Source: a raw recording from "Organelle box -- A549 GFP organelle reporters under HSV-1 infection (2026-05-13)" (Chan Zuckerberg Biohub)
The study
Live A549 human lung adenocarcinoma cells, each well carrying one of eight GFP-tagged organelle markers, were left uninfected or given mCherry-tagged herpes simplex virus 1 (HSV-1) at MOI 3 and imaged every 3 h on a spinning-disk confocal. The collection lets organelles be compared with and without infection. Nobody chose this field for what it shows, so it may be uneventful.

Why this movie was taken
It is one of 16 fields of the infected RAB11A well (C5); nine fields of an uninfected well (D5) are the control. Fields of one well may overlap and are not independent replicates. Top left: GFP-RAB11A (recycling endosomes), a maximum projection that may not span the cells' whole depth. Top right: label-free phase, one plane. Bottom left: the virus's mCherry, which fills infected cells, one plane. Bottom right: Hoechst (DNA), one plane. Eight frames, at 0, 3, 6, 9, 12, 15, 18 and 21 h after virus was added; 0.352 µm per pixel. Cells can move, divide or detach unseen between frames. Contrast is fixed, with gamma 0.7 for fluorescence; the brightest parts can saturate. Bleaching, drift and focus are uncorrected.

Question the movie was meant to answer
Do the distribution and brightness of RAB11A, the cells' shape and their nuclei change over 21 h after HSV-1 is added, and how does any change relate to the mCherry signal in each cell?

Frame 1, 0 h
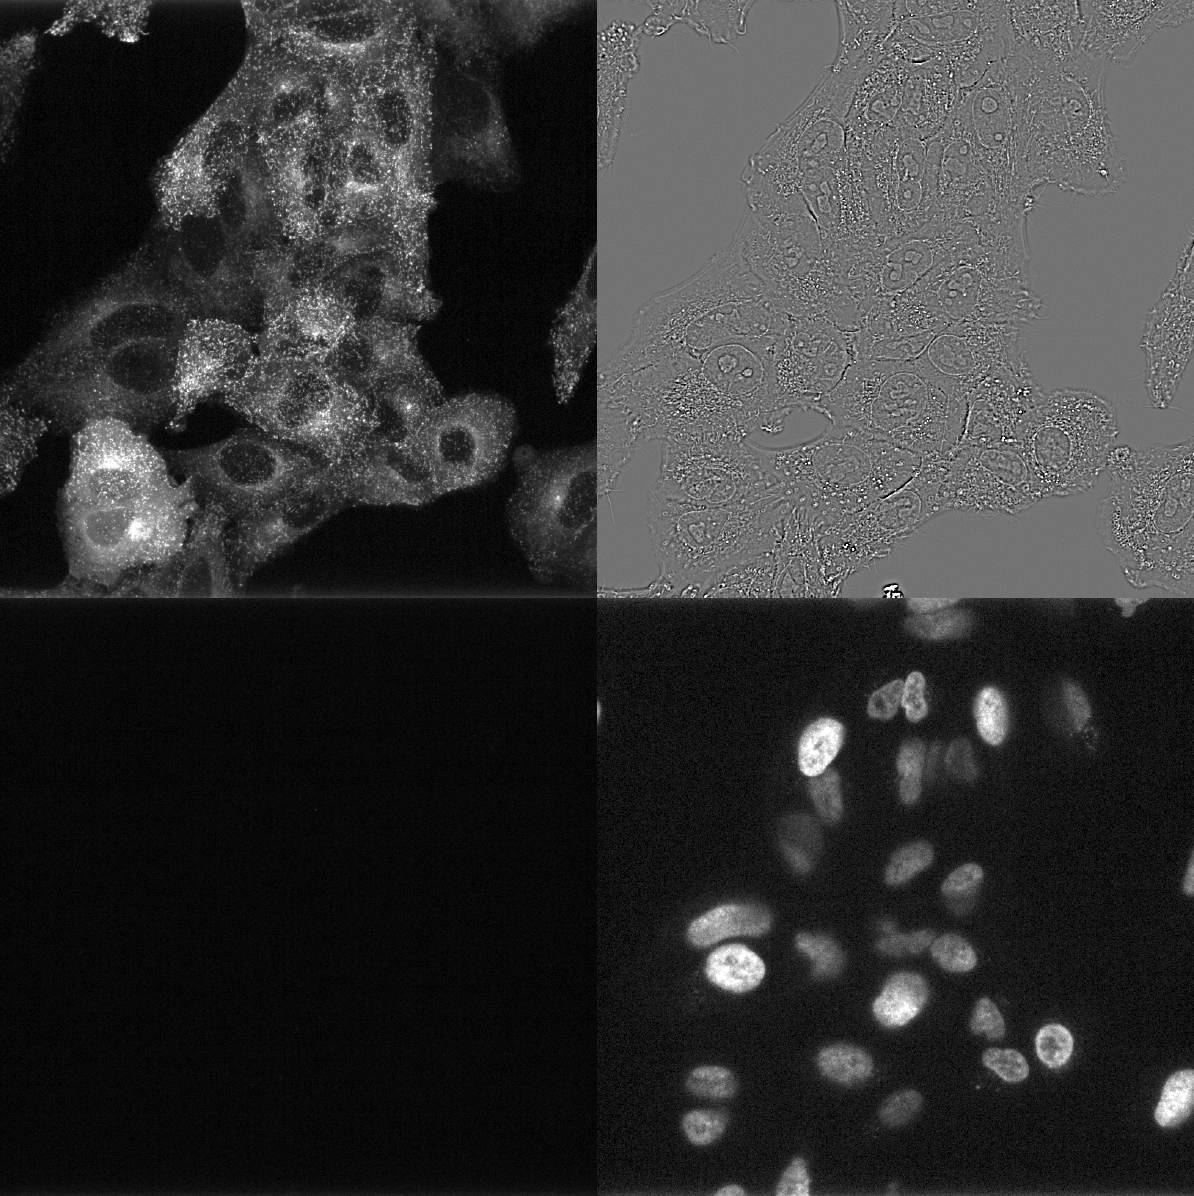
These A549 cells are lung epithelial tumour cells growing as a spread, cohesive island, and their recycling endosomes are marked by GFP-RAB11A. RAB11A is a small GTPase that, when GTP-bound and membrane-attached, recruits effectors and motors to return internalised receptors and membrane to the surface. Here it marks many scattered puncta, with bright juxtanuclear accumulations in some cells that probably are pericentrosomal recycling compartments. The diffuse signal probably includes cytosolic RAB11A, and the nuclei are largely excluded. GFP level already varies severalfold between neighbours, so each cell is best compared with itself.

HSV-1 delivers its genome to the nucleus, replicates there, and then acquires its final envelope from cytoplasmic membranes. In other cell lines, depleting RAB11 lowered virus yield, and endocytic membranes have been implicated in envelopment, so this compartment could be redirected during infection.

At 0 h the cells are effectively at baseline: mCherry is at background, so no viral reporter expression is detectable, though this does not exclude bound or entering virus. Phase shows flat, attached cells with clear nucleoli. Hoechst shows mostly smooth, oval nuclei with textured chromatin, plus a few lobed ones that predate any infection effect; dim nuclei may simply lie outside the single plane.

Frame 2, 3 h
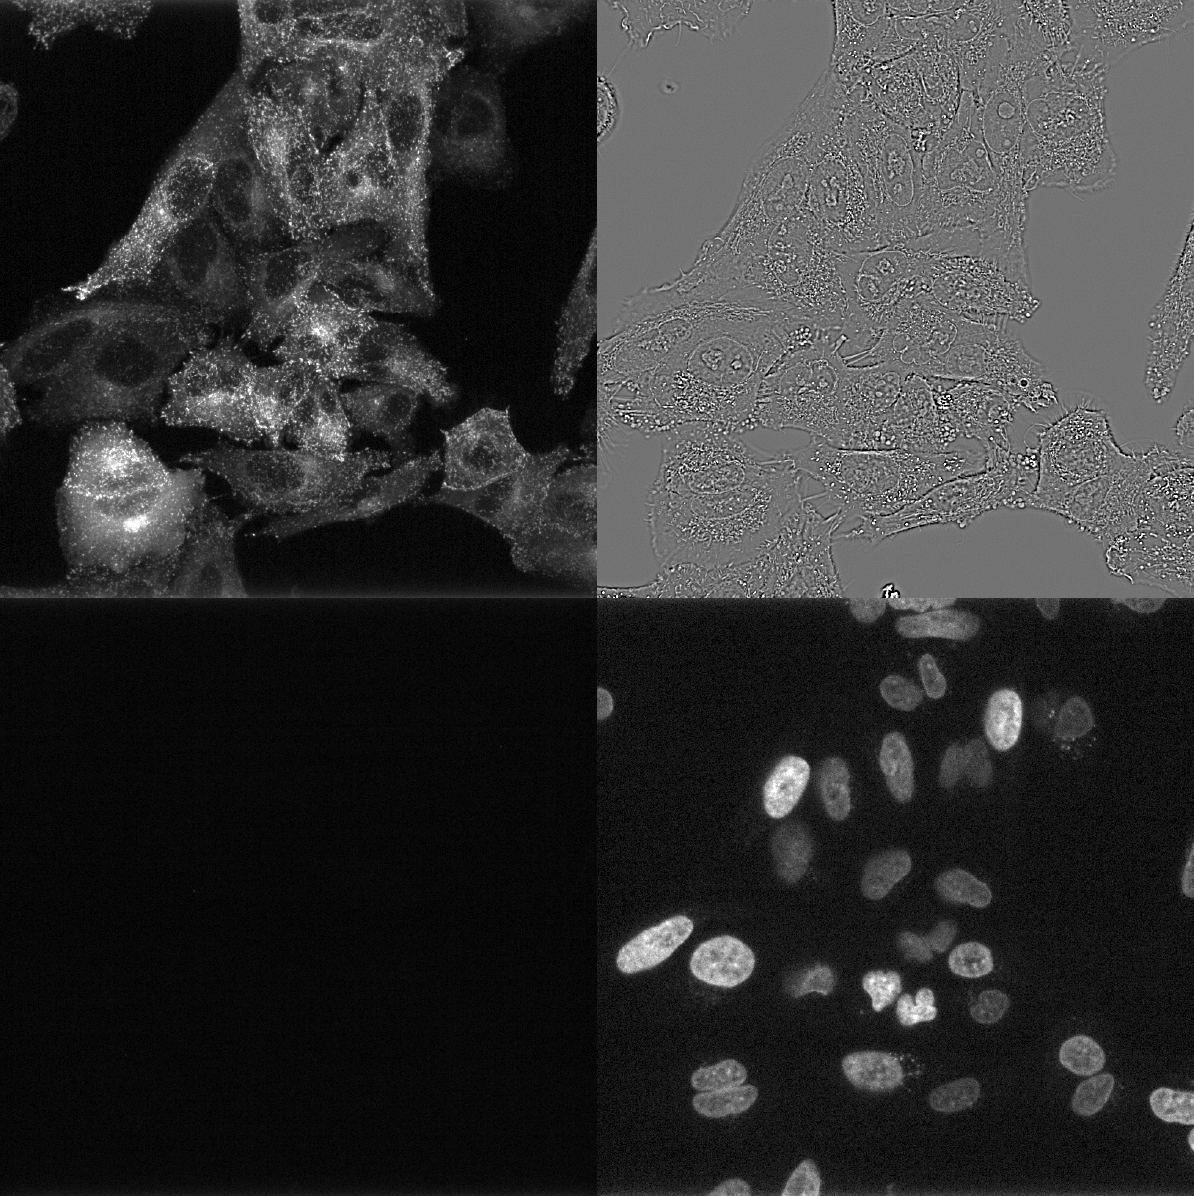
The cells are still behaving like a motile, cycling epithelial population, with no detectable viral reporter: mCherry stays at background. That fits the first hours of infection, when in other HSV-1 work genomes reach the nucleus and early genes begin, but a cell without mCherry could be infected or not.

One cell near the lower centre of the island probably divided. Its single large, bright nucleus has given way to two smaller, bright, lobed nuclei side by side, as expected of daughters soon after mitosis; mitosis itself was not captured. Their lobing therefore need not be viral damage.

Cells have also shifted and elongated, opening narrow gaps at the lower edge, which ordinary migration can explain. RAB11A remains punctate, and the bright juxtanuclear accumulations persist in the paired cells at the lower left, so recycling endosomes show no general collapse or dispersal. Hoechst puncta beside two nuclei are probably dye or DNA in endolysosomes; one group was already present at 0 h.

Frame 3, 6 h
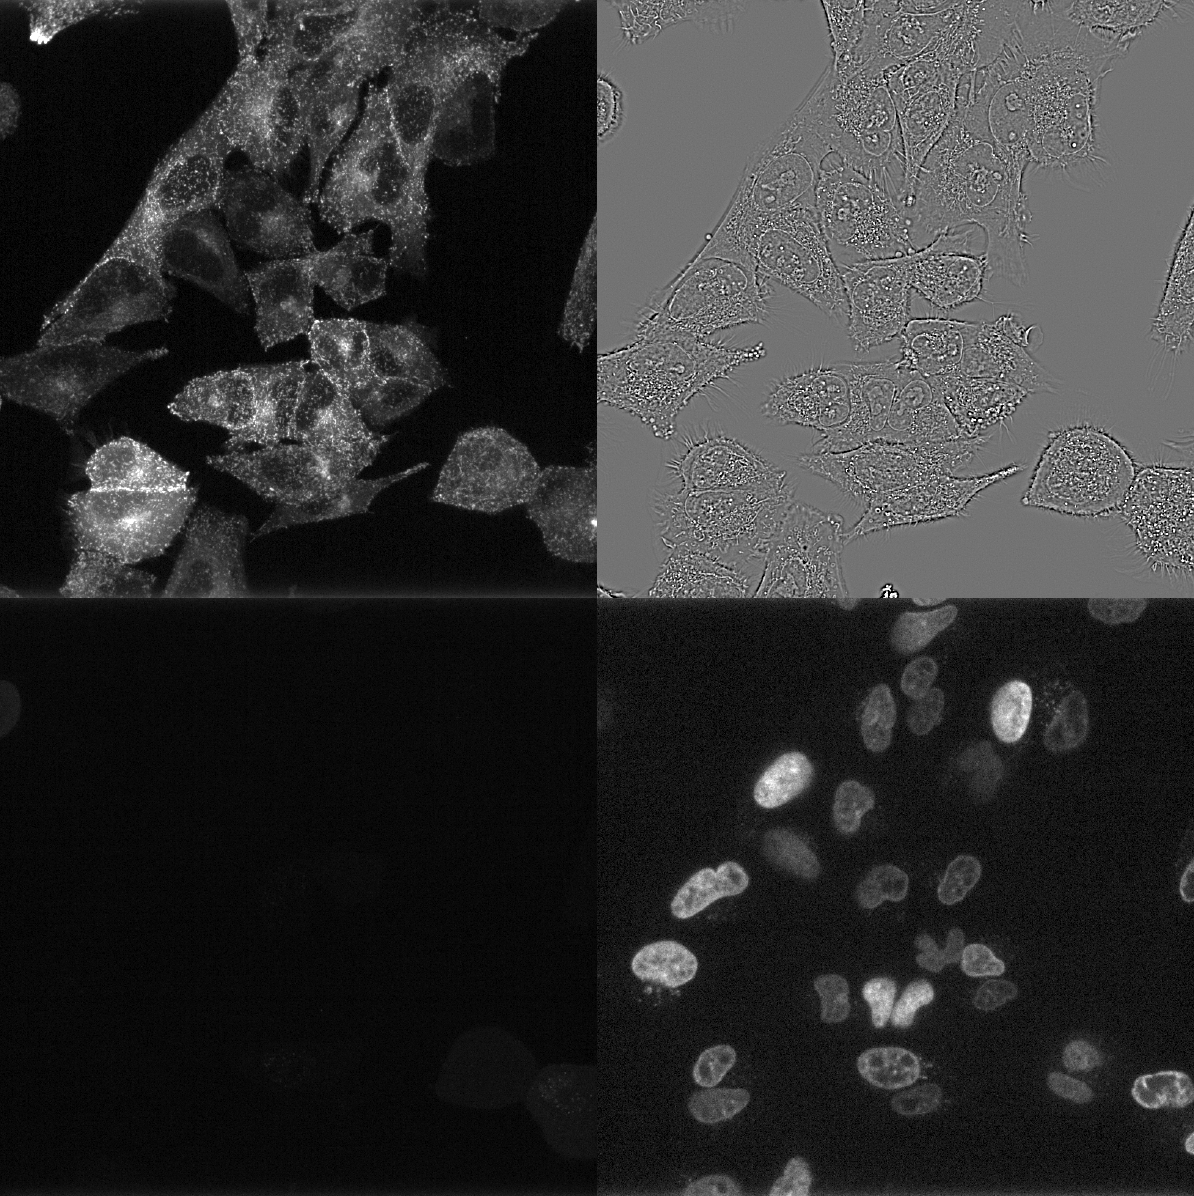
Infection has probably reached viral gene expression in some cells. mCherry is above background in the two neighbouring cells at the lower right and one at the left edge, and barely so in central and lower-centre cells. Fine mCherry puncta gather over nuclei in the lower-right corner cell and the lower-centre one. They were absent at 3 h and come with a weak diffuse rise, so they are probably early viral product rather than autofluorescence. Host chromatin is also reorganising: in these same two cells Hoechst outlines the nuclear rim around dark interior areas. In other HSV-1 work, growing replication compartments displace chromatin this way (PMC6832731), though enlarged nucleoli remain possible here.

The first fusion has probably happened. Two lower-right neighbours, separated by a sharp RAB11A step at 3 h, now form one rounded cell with two nuclei and even RAB11A and mCherry; overlap could mimic this.

The island is pulling apart, with cells covering about 62% of the field against 70% at 3 h, and fine spikes, probably retraction fibres. Many retracting cells lack detectable mCherry. Uninfected fields spread over the same hours, so retraction is probably linked to infection and precedes the visible reporter.

RAB11A remains punctate, but the lower-left pair's juxtanuclear accumulations have weakened while a bright line marks their contact, from moved membrane or overlapping edges. The presumed daughters' nuclei have smoothed.

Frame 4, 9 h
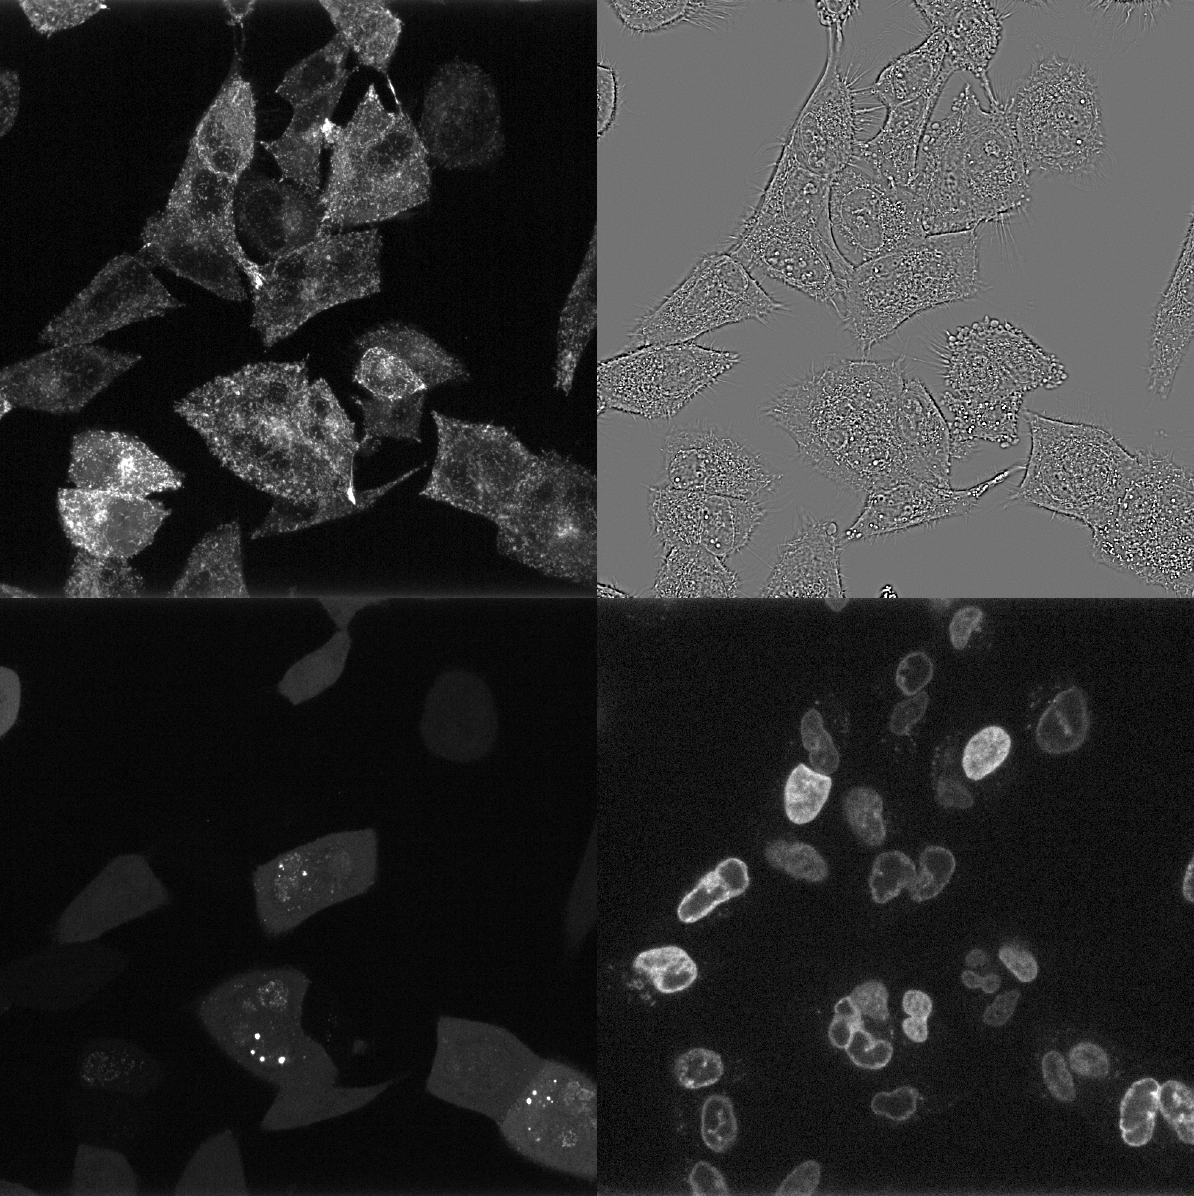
Infection has moved clearly into viral gene expression: mCherry now fills about a dozen cells, at differing levels. In most of them host chromatin is pushed to the nuclear rim around large dark interiors, whereas bright nuclei in mCherry-negative cells of the upper island remain evenly textured. This favours expanding replication compartments over the enlarged nucleoli considered at 6 h. The brightest mCherry puncta lie mainly over such nuclei and may mark reporter concentrated or aggregated there.

Some infected cells have probably fused. Two central neighbours now appear as one cell with adjoining nuclei and continuous mCherry, and a larger cell at the lower centre holds a cluster of nuclei. Viral glycoproteins can drive such fusion, although overlap or unseen rearrangement could mimic it.

RAB11A stays punctate in mCherry-positive cells, without consistent brightening or loss. Bright patches form where retracting cells still touch, perhaps from bunched membrane. The lower-left pair's contact line has given way to a partial gap, and the upper cell again shows a juxtanuclear focus, so that earlier shift was not lasting.

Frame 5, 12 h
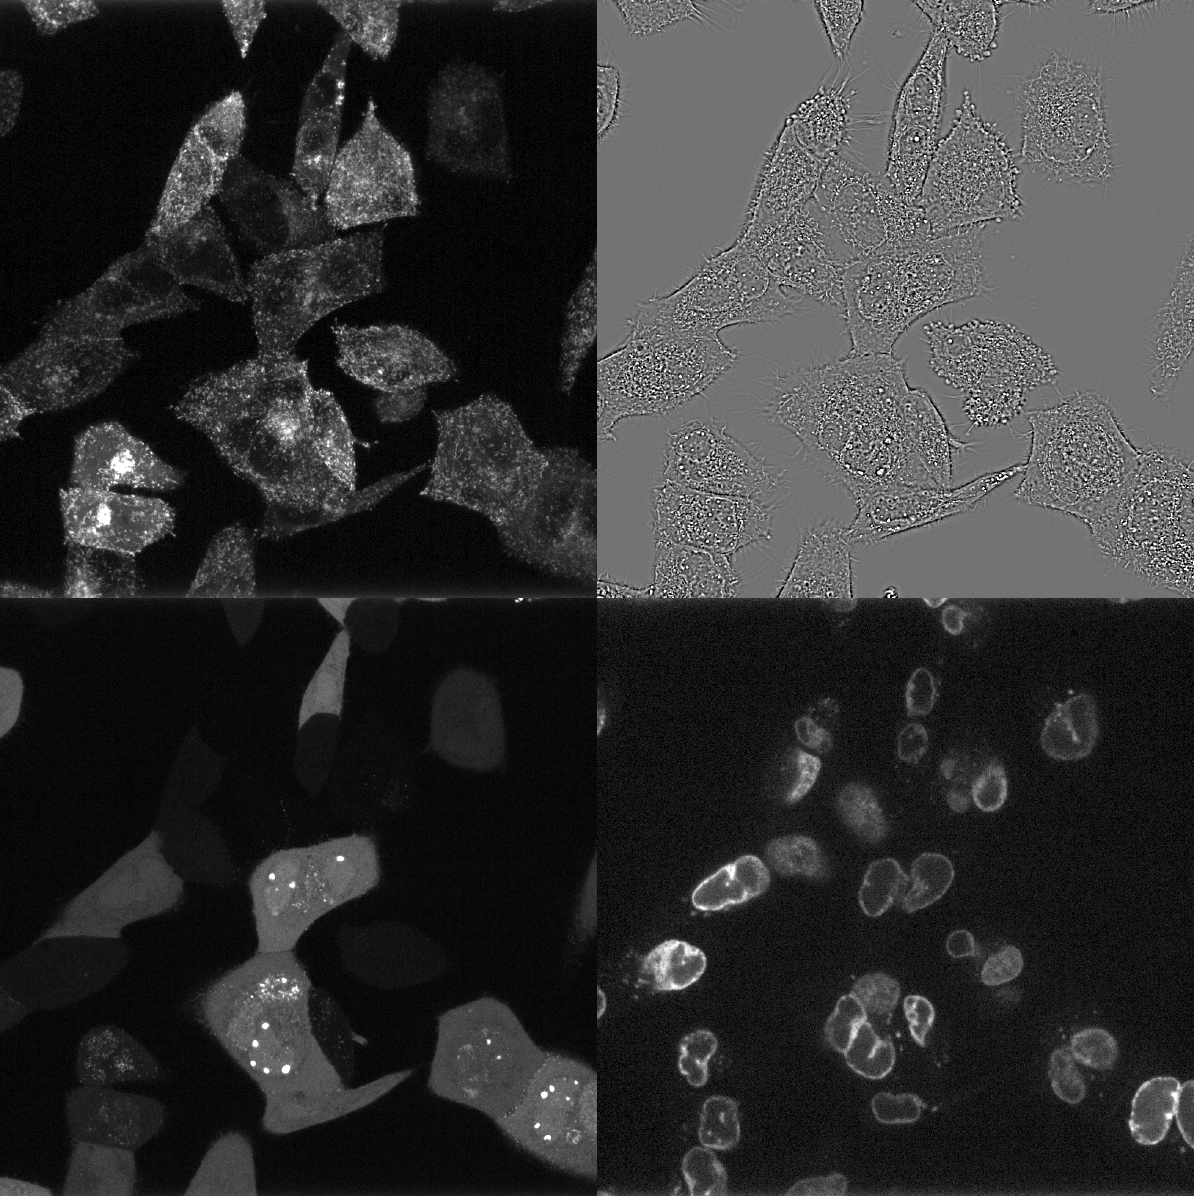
Infected cells are accumulating viral product while more cells enter visible infection. mCherry rises in most cells already positive and appears faintly in many of the dark ones, from a late first round or from spread. The two brightest, evenly textured nuclei of the upper island have changed: one now has a chromatin rim around a dark interior, the other is dimmer and uneven. Their cells show only faint mCherry, so chromatin can reorganise before the reporter is strong.

RAB11A has gathered into compact, bright juxtanuclear masses in both lower-left cells and amid the clustered nuclei of the lower-centre cell. In the upper lower-left cell, mCherry also concentrates at the mass, about threefold above the surrounding cytoplasm. The bright RAB11A foci of 0–3 h carried no such signal, so this is not crosstalk. Viral product is probably collecting in or beside recycling membrane, possibly at envelopment sites. Other strongly positive cells lack a compact mass.

Fusion continues. Right of centre, a RAB11A-bright cell and its dimmer neighbour, still sharply separated at 9 h, have probably merged into one oval cell with two visible nuclei, even RAB11A and faint mCherry; overlap remains possible. Sharp mCherry steps still separate several other neighbours.

In the central binucleate cell, fine mCherry puncta over one nucleus have given way to fewer, larger foci over both. Some left-hand cells have regained contact.

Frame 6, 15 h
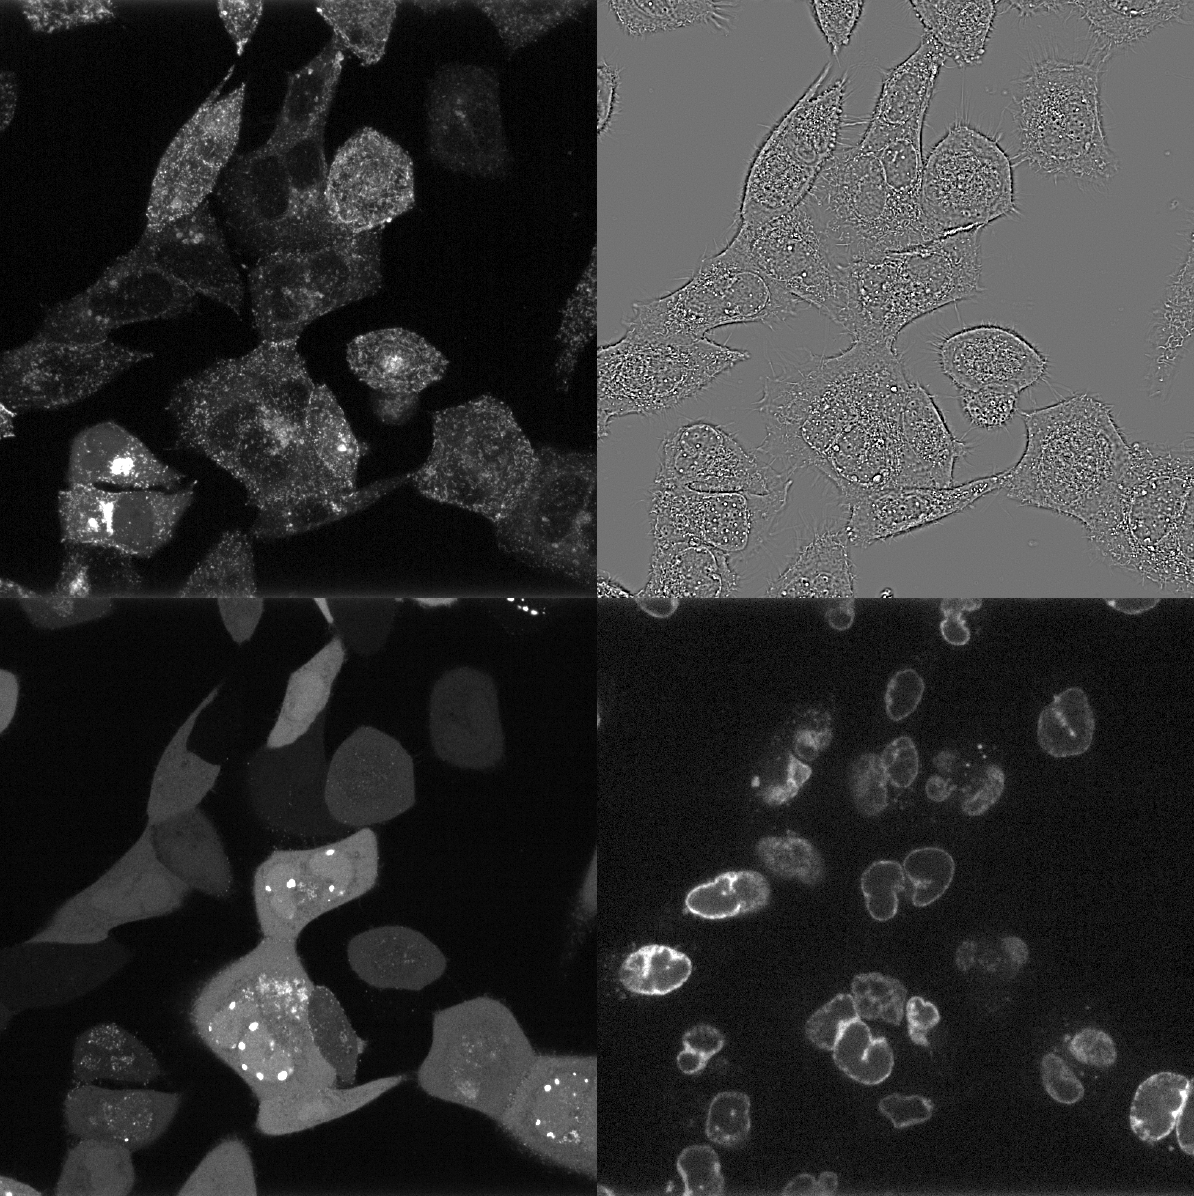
Visible infection is reaching the late cells. mCherry now fills the upper-right cell, which showed only faint puncta at 12 h, and rises in the oval cell to the right of centre; both also round up and lose corners or ragged edges, probably as adhesion and cytoskeleton change. One upper-left cell stays dark beside a brightening neighbour.

A faintly positive upper cell and its nearly negative neighbour have probably fused: dim mCherry now spans both nuclei in one broad, spread cell, and the RAB11A step between them is gone, as expected if cytoplasm mixed, although overlap remains possible.

The RAB11A mass enlarges and becomes irregular in the lower of the lower-left pair, from about 35 to 60 µm², but stays near 50 µm² in the upper cell, where mCherry remains concentrated at it. Juxtanuclear foci appear or strengthen in the cell below and the oval cell. The strongly positive lower-centre cell's mass has instead loosened, so clustering does not scale with mCherry and may be stage-dependent.

Chromatin clearing spreads to the lower-centre cell's third nucleus. Two compact mCherry foci disappear from a lower-right cell, so coalescence is not general, though they may have left the plane.

